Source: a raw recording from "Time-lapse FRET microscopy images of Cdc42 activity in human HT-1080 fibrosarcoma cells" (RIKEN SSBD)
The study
Human HT-1080 fibrosarcoma cells expressing Raichu-Cdc42 (11 recordings) or Raichu-Rac1 (8 recordings), one sensor per cell, were replated on collagen-coated glass for about 1 hour and imaged during spontaneous random migration, to relate local GTPase activity to edge protrusion and retraction.

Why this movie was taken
It is one of the eight Rac1 recordings, not selected for any event. The live cell is in 10% serum, with no stimulus or drug recorded. Widefield, 60x oil. Both panels show the same field at the same time. Left, grey: CFP + FRET (YFP) emission, the amount of membrane-targeted sensor, not activity. Right: FRET/CFP ratio, reporting Rac1 activity, blue (1.99) through green and yellow to red (2.70); brightness follows sensor intensity and very dim areas are black. Each panel is 148 µm wide. There are 121 consecutive frames with no timestamps: the archive lists 10 min per frame, but about 1 min is inferred as more likely, so use frame numbers. Background was subtracted and channels smoothed before division, without bleaching correction: slow whole-cell colour drift may be technical, fine speckle is noise, and ratios at dim edges or on debris are unreliable.

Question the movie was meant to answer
How is Rac1 activity distributed in the cell over time, and how, if at all, does it relate to movements of the cell edge?

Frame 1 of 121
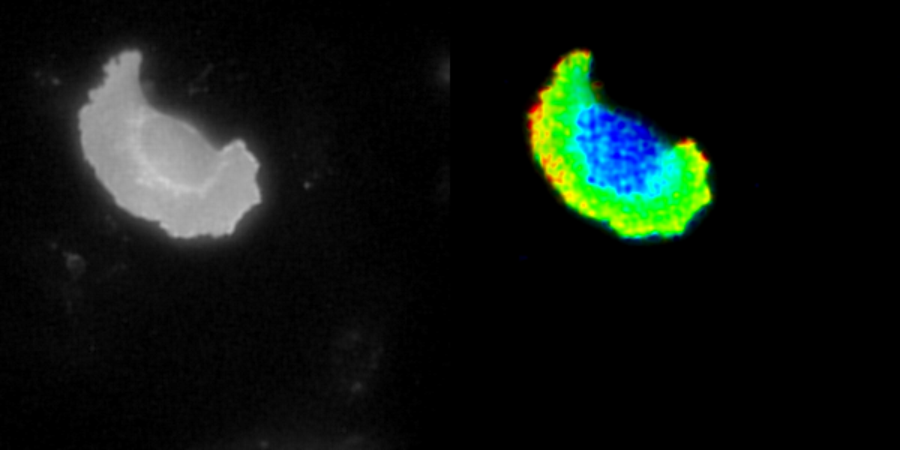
This HT-1080 fibrosarcoma cell crawls on collagen by pushing out a thin, actin-filled lamella while integrin adhesions hold it and myosin pulls the rear in. Rac1 is a membrane GTPase that exchange factors load with GTP and GAPs switch off. In other cells its active form drives branched actin assembly through WAVE and Arp2/3. The Raichu-Rac1 sensor reports the local balance of these opposing activities, and the recording asks whether that balance follows edge advance and withdrawal in an unstimulated cell.

The cell is already spread and polarised: a broad lamella fans out along its convex side, while the nucleus sits close to the smooth, concave margin, probably the rear. Brighter sensor patches beside the nucleus are probably internal membranes. Rac1 activity rises from the cell body to the periphery and peaks along one flank of the convex rim and at the horn tips, although sensor amount is fairly even across the lamella, so the gradient is not simply sensor abundance. The low ratio over the nucleus may partly reflect thickness and out-of-focus internal sensor, and the dim fringe along part of the rim is unreliable. The shape suggests migration toward the convex side, but one frame cannot show which edges are moving.

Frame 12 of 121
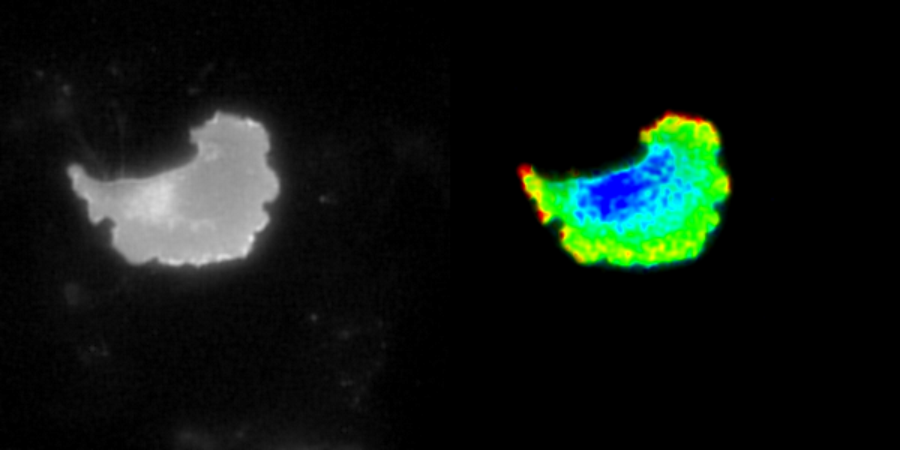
The cell is shifting its body off one horn and spreading at the other, which turns its axis. The upper horn thinned to a stalk with a bulbous tip by frame 4 and had snapped in by frame 7. This fits myosin pull overcoming its last adhesions, and faint strands on the collagen are probably retraction fibres. The neighbouring flank, where Rac1 was highest, pushed out a small lobe but then narrowed into a new tail, whose tip pulled in by about 14 µm at frame 12. Meanwhile the opposite horn grew steadily into a broad lobe with high Rac1 at its rim, and the convex margin crept forward by up to about 9 µm.

High Rac1 therefore accompanies the growing lobe, but it also lingers on anchored tips that do not advance. In both horns activity drained from the part about to be lost over several frames, and the tip itself lost it only in the last frame or two before letting go; the thin, dim tips make their ratios less certain. The lowest ratio now lies over the bright patch beside the nucleus rather than the nucleus itself, supporting a contribution from less active sensor on internal membranes.

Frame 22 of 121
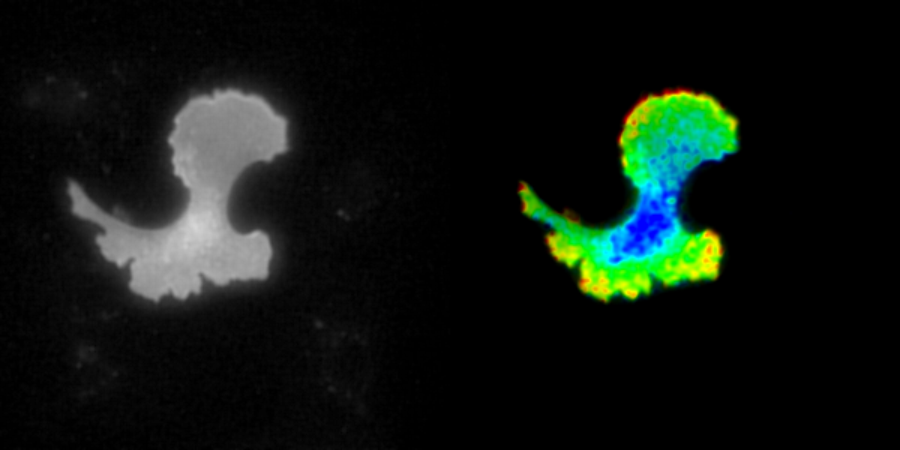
The cell is splitting its single lamella into two competing fronts by giving up the margin between them. A notch beside the upper lobe by frame 14 deepened into a smooth bay, and the edge there withdrew about 15 µm by frame 22. Its arc, slung between two spread lobes, suggests contractile actin under tension between adhesions. Meanwhile the upper lobe rounded into a fan, advancing about 7 µm with its highest Rac1 along the rim, and the lower lamella pushed out uneven, Rac1-high lobes separated by small clefts.

The collapsing flank lost its active Rac1 band: by frame 17 its ratio had fallen near the notch, just before much of that edge pulled in. This fits local Rac1 loss letting contraction win, but low-ratio membrane from the interior may simply now border the bay. The tail also thinned and lost activity while its tip stayed anchored, so its earlier high signal was not lasting. The low-ratio, sensor-bright body has shifted into the neck between the fronts, and neither front has yet won.

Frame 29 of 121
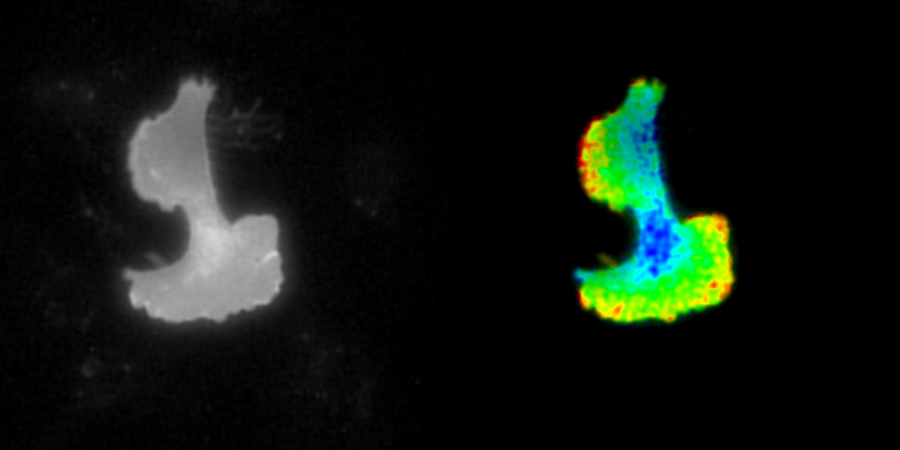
The upper front is turning as it loses Rac1 activity in one half and keeps it in the other. The ratio fell across the half bordering the bay from about frame 22 and was lowest by frame 25, while its outer corner still held its place. At frame 26 that half snapped in by roughly 20 µm, leaving retraction fibres on the collagen and, by frame 27, a straight, taut margin. The drop came first, over several frames and in a still-spread region, so here it is not simply interior membrane reaching the edge. Less Rac1-driven actin assembly probably let myosin tension peel the adhesions, although early contraction could also have lowered Rac1.

The opposite rim stayed Rac1-high and advanced about 14 µm. Below, the old tail pulled in by frame 24, and the active lamella filled its clefts and crept outward as a smoother front. The low-ratio body remains in the neck, with the two fronts still facing different ways. The upper tip is narrowing as its ratio falls, so it may become the next tail.

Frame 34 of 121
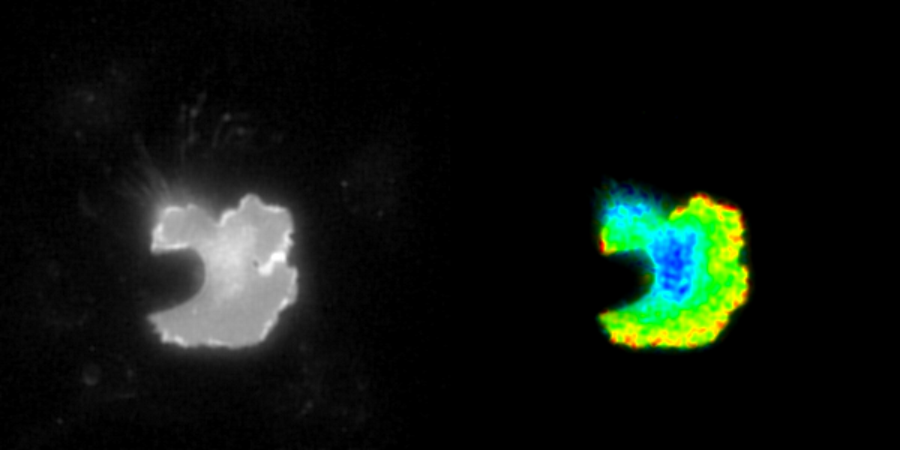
The cell has ended the contest between its fronts by collapsing the upper one. The narrowed tip snapped in by about 20 µm by frame 30, so it was released before becoming a lasting tail. The remaining upper lobe kept a Rac1-high outer rim and advanced several micrometres through frame 32. Activity was already slipping behind that rim, and it dropped steeply across the lobe in frames 32–33 as the lobe stalled. By frame 34 the lobe had pulled in by roughly 25 µm, leaving a fan of retraction fibres and a low-ratio stub.

This order again fits waning Rac1 letting myosin tension and pull from the opposing front break adhesions. The decline spans several frames while the surviving rim keeps its ratio, so it is local and not a one-frame flicker. Earlier tension could still have caused both the stall and the ratio drop. The ratio at the stub's blurred, dim fringe is unreliable.

The surviving lamella crept outward by about 5–8 µm with a continuous Rac1-high rim, although its lower horn pulled back. The low-ratio body now lies behind this single, C-shaped front.

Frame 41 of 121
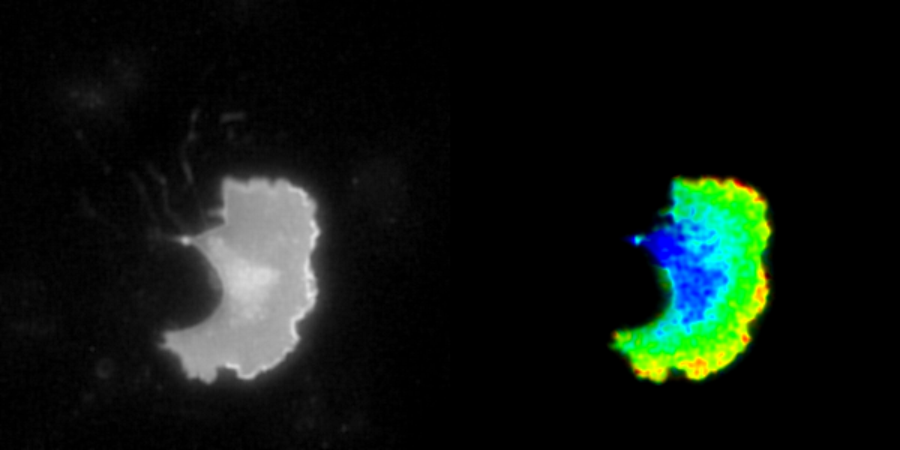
The cell is consolidating one front and turning the remnant of the losing one into a tail. By frame 36 the stub had stretched into a stalk with a bulbous, anchored tip. That tip kept high Rac1 through frame 37, dimmed by frame 40 as it thinned, and pulled in by about 12 µm by frame 41, leaving fibres on the collagen. Rac1 activity thus lingered on a trapped scrap of lamella without making it a front, and tension probably broke its last adhesions.

The sensor-bright fold in the cleft of the main front disappeared by frame 37 as the flanking lobes joined. It had no matching ratio peak, suggesting piled-up membrane. The upper rim advanced about 4 µm while its ratio peaked in frames 35–36, then slowed; its inner flank later lost activity and withdrew about 6 µm. The other rims gained roughly 6–10 µm. The low-ratio zone has widened into the concave rear, sharpening polarity, although whole-cell drift may contribute.

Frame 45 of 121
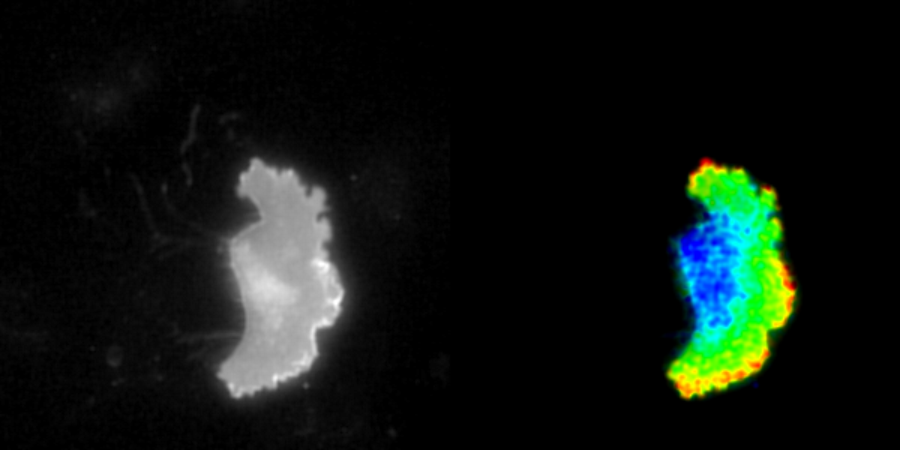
The cell completes its turn into a single crescent by releasing both rear anchors, and its front then begins to break up again. The stalk pulled in by about 10 µm by frame 42. Rac1 activity had been slipping across the lower horn since about frame 40 and was lowest at frame 42, when the horn's edge turned jagged while its tip still held. By frame 43 the horn had collapsed by roughly 20 µm, leaving fibres and a nearly straight, low-ratio rear. The drop again came before collapse, fitting loss of Rac1-driven assembly letting myosin peel adhesions, though early tension could cause both.

The new lower end is Rac1-high straight after the collapse, so the signal re-forms at the surviving rim. The middle of the convex margin advances about 8 µm under an intensifying Rac1-high rim, and the upper tip extends about 7 µm under another peak. Between them, the upper flank has stalled, cut by clefts as its ratio falls. A bay now narrows the upper lobe from behind, making it the probable next weak point.

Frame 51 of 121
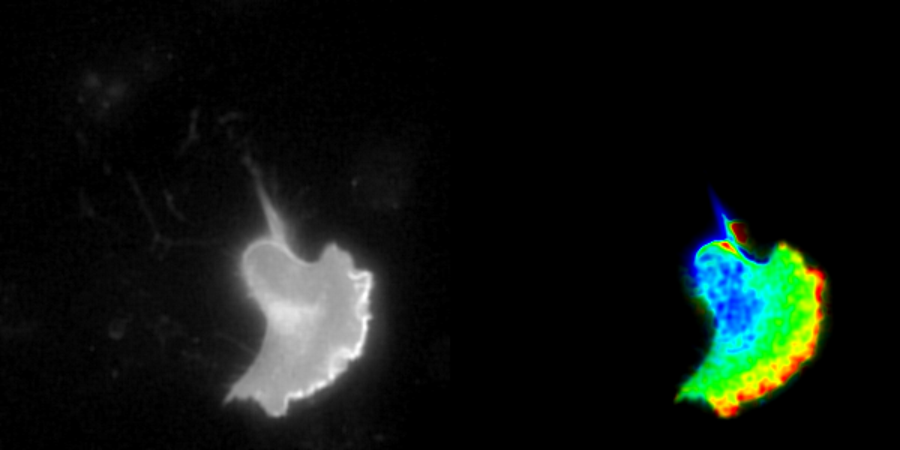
The cell settles on one front by turning its upper lobe into a tail and releasing it. The cleft upper flank loses Rac1 activity through frame 47 while its corner still holds as spikes, then pulls in by about 12 µm by frame 48, leaving fibres. This again puts the ratio drop before collapse, although early tension could cause both. The lobe did give way as predicted, but mainly from its outer flank. It then thins as its ratio falls from the neck outward. Its tip keeps some activity and grip until frame 50, so residual Rac1 does not rescue it.

By frame 51 myosin tension and front pull have probably broken those adhesions. The stalk seems to have moved between the two sensor exposures, so its extreme ratios are not Rac1 activity, and the recoil is fast.

Meanwhile the convex margin advances 6–10 µm under a continuous Rac1-high rim, where brighter sensor suggests ruffled membrane. The lower horn's ratio falls as it tapers, so it may be the next tail.

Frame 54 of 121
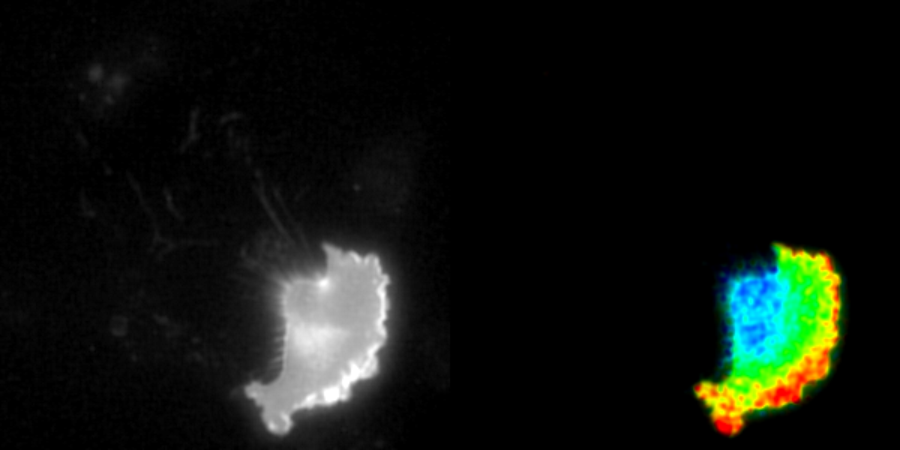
The cell finishes releasing its rear: by frame 52 the stalk is gone and the rear margin around the nucleus has recoiled by about 8–10 µm, then it barely moves. Such fast, then stalled, movement fits stored myosin tension being freed as adhesions break. The cell leaves fine fibres on the collagen, and membrane probably gathers into the sensor-bright spot at the stalk's root, which has no matching Rac1 peak.

The lower horn does not become the next tail, as I suggested. Its thin tip withdraws with a falling (but dim, unreliable) ratio at frame 52, then the stump swells into a Rac1-high lobe and regains about 5 µm by frame 54.

The front advances about 5 µm, and its Rac1-high band widens below and spreads across the upper rim only in frames 53–54, after the recoil. In other fibroblasts, tail release triggers spreading at the front; lower tension may similarly favour Rac1 here, though this is one event. The rear stays low, so this is not whole-cell drift.

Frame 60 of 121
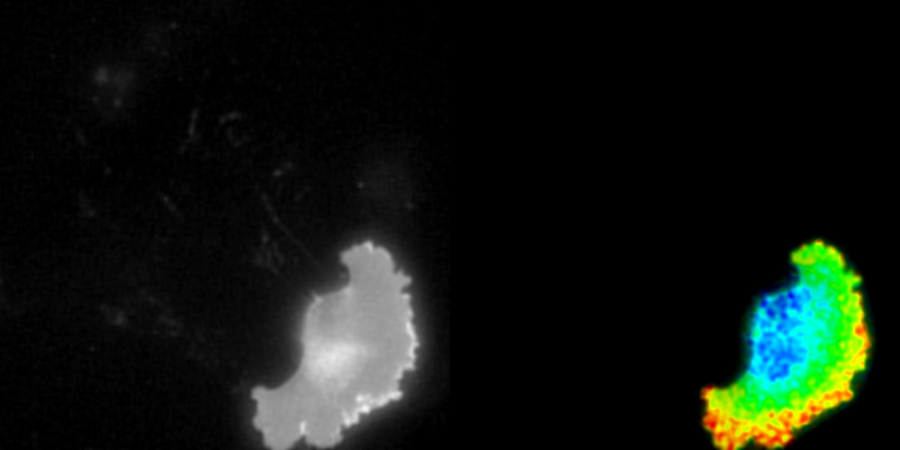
The cell now crawls as one crescent, with front and rear moving together: the convex margin advances about 9 µm while the concave rear follows by about 6 µm. The rear slides smoothly as its fibres detach one by one, and the sensor-bright spot at the old stalk's root fades by frame 58, suggesting that gathered membrane is reabsorbed. No anchor holds long enough to build a sudden recoil.

The broad Rac1-high band that followed tail release narrows after frame 56, yet the front keeps advancing, perhaps slightly slower. The burst was therefore transient, and a thin active rim suffices for steady protrusion. The lower end, cut off by the field border, stays Rac1-high and spreads into two lobes with a cleft between them, which argues against drift alone. Its thin outer corner dims at frame 57, withdraws, then broadens with renewed activity.

The upper lobe rounds up, but its inner corner pulls back. By frame 60 its ratio has fallen and its outer flank is spiky, as before the earlier collapse, so it may give way next.

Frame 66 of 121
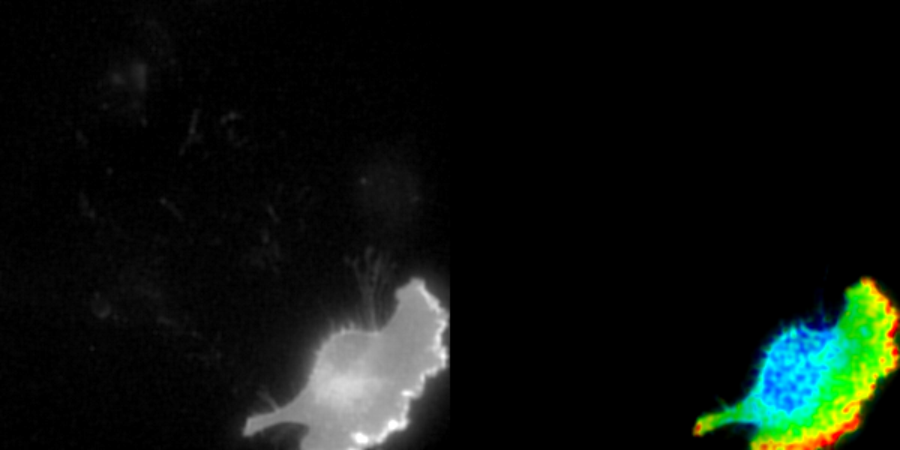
The cell again turns by giving up its upper lobe, as predicted. Rac1 activity drains from the lobe over frames 61–63 while its tip holds and its outer flank frays into clefts and spikes. By frame 64 the lobe has snapped in by roughly 20 µm, leaving a fan of fibres and a low-ratio margin whose bright sensor suggests bunched membrane. A slow Rac1 decline before an abrupt release fits weakening protrusion that lets myosin tension peel the adhesions, though rising tension could drive both.

The flank just across the clefts keeps its Rac1, so the loss is local. It becomes the new upper end, and its tip gains Rac1 activity over frames 64–66 as the front advances. The rest of the visible rim keeps its earlier level, so this release brings no broad burst like the one after the earlier tail release. The front gains about 10 µm and reaches the field border.

At the lower end, the cleft between the lobes opens into a bay from frame 63. The outer lobe, already less active behind its tip, thins into a tail whose anchored tip stays Rac1-high without advancing.

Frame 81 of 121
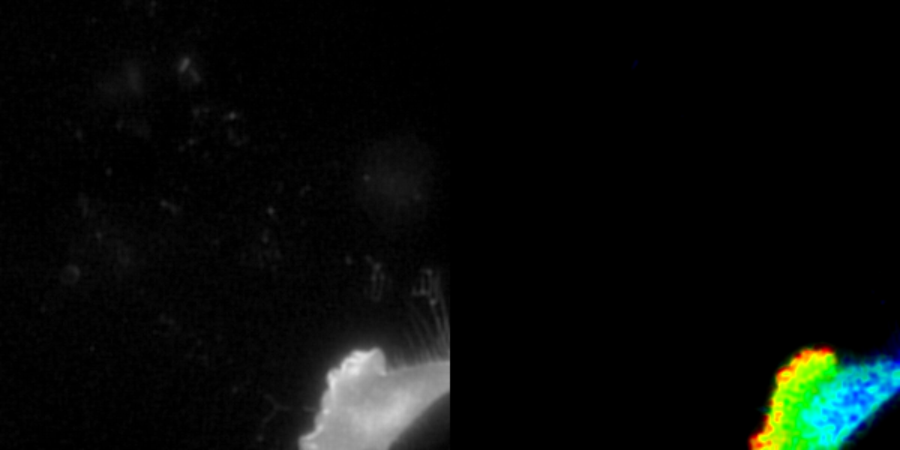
The cell nearly reverses direction, turning its old front into a rear. The tail snaps in by about 20 µm at frame 67 and by nearly 30 µm by frame 69, leaving branched fibres. Its tip was still Rac1-high in frame 66, although the shaft behind it had already lost activity. Rac1 activity then falls along the advancing convex front while persisting at its lower end, where by frame 71 it wraps around the corner beside the released tail. The new front therefore probably grows from a surviving flank, although part of the cell is out of view.

From frame 73 the old lower front withdraws, and by frame 76 it is a smooth, concave, low-ratio margin. The upper lobe also loses activity as it narrows, but its tip holds until it collapses by roughly 15–20 µm at frame 78. Rac1 loss again precedes retraction, consistent with myosin tension overcoming weakened protrusion, though tension could act first.

The Rac1-high corner fans out by more than 10 µm toward the vacated side. Opposite changes in one cell argue against drift.

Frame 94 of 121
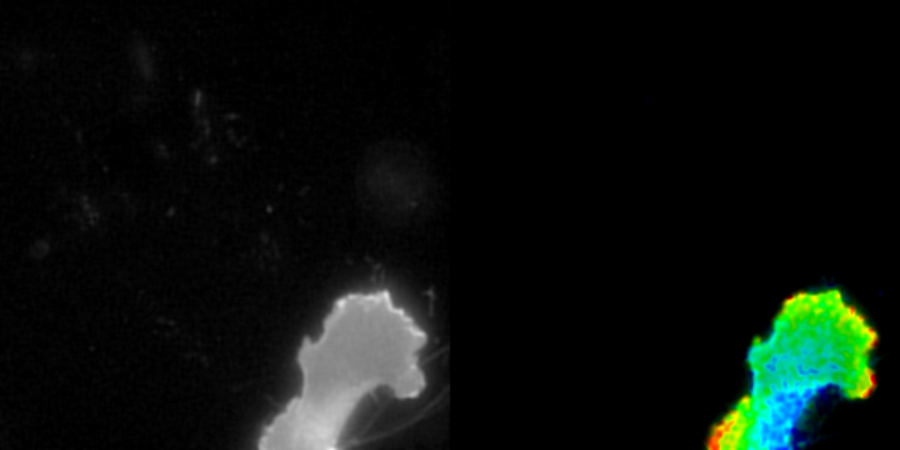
The cell releases its remaining rear arm, builds up the new front beside it, then begins to split that front. The Rac1-high zone at the corner had already been growing through frames 80–82, while the arm still held, so this release did not start it. By frame 83 the low-ratio arm has recoiled by at least 14 µm, leaving taut fibres and a sensor-bright knob without a ratio peak, probably gathered membrane. The knob stays bright until it slides out of view near frame 93, so it is not quickly reabsorbed. The active zone continues to widen, and by frames 85–87 high Rac1 wraps around the corner onto the flank facing the lost arm. The lobe swells into a dome that advances about 19 µm by frame 94. It spreads onto collagen the cell had recently vacated, so retraction there does not prevent renewed protrusion.

The broad Rac1-high zone is transient: from about frame 89 it narrows to a rim, strongest at the rear-facing corner, while advance slows modestly. The opposite flank loses activity by frame 92 and sinks into a shallow bay, separating the dome from a second Rac1-high lobe below. That lobe stays active, so drift alone cannot explain the decline. The neck between them probably carries tension from both fronts.

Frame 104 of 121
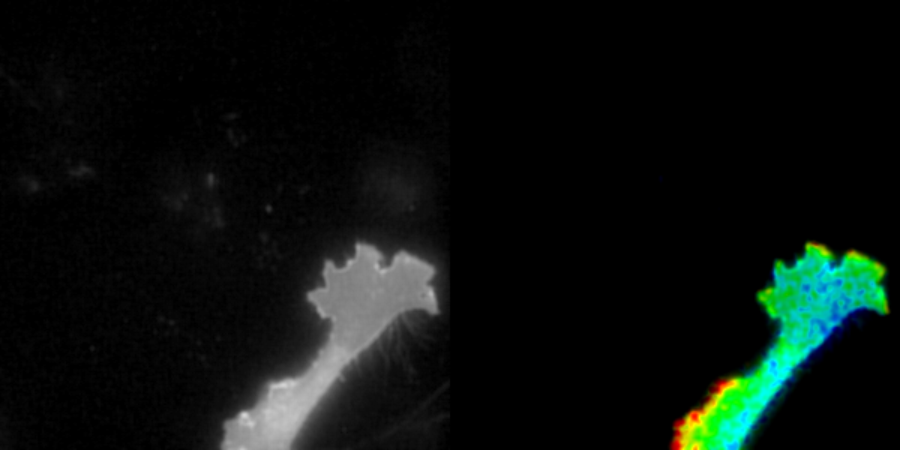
The cell stretches itself between two competing fronts while their shared rear margin pulls in. The dome's rear-facing corner, its Rac1-high point at frame 94, narrows to a stalk by frame 97 with only its tip still active. It is a low-ratio spike by frame 99, still in place, and nearly gone by frame 102, leaving many fine fibres along a long, taut concave edge. High Rac1 does not turn this tip into a front, but its activity drains before it gives way, and tension between the fronts probably then peels its adhesions.

The dome's outer rim advances about 15 µm, mostly after frame 99, and an active side lobe swells over the bay by frames 101–102. By frame 104 activity inside the dome has fallen and remains highest at a few projecting corners, with deep clefts between them. Advance thus continues as Rac1 declines, but this fraying resembles earlier lobes before collapse.

The lower front stays strongly Rac1-high and spreads about 12 µm outward, so the dome's loss is local. The thinning neck makes the dome the likelier next tail.

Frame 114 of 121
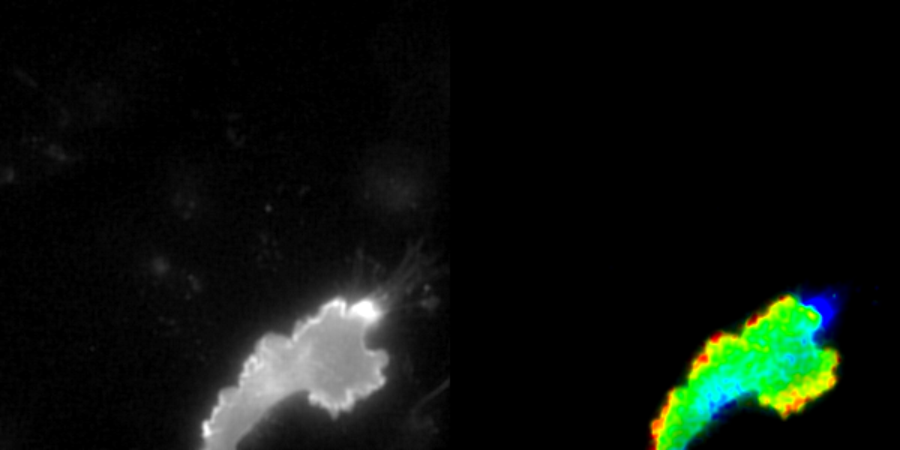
The cell gives up the dome, as predicted, but turns the neck behind it into a new front. Rac1 activity rises through the neck by frame 106 while its rear margin is still straight. By frame 107 a small lobe pushes out there, and by frame 114 it has advanced about 15 µm under a Rac1-high rim, with a second active lobe on the opposite side. A taut rear can therefore be re-polarised, and here activity precedes protrusion.

The dome's ratio falls meanwhile, and by frame 109 its inner half has pulled in to a spike. It becomes a low-ratio arm whose small side tip stays active until frame 111, dims, and by frame 114 has gone with the arm, which recoiled at least 25 µm. The arm leaves fibres and a sensor-bright, low-ratio knob, probably gathered membrane, though fast recoil may distort that ratio.

The neck's rise began before this release, so earlier bursts need not have been triggered by recoil alone. Neck and dome may instead compete for Rac1 activators, and their opposite changes argue against drift.

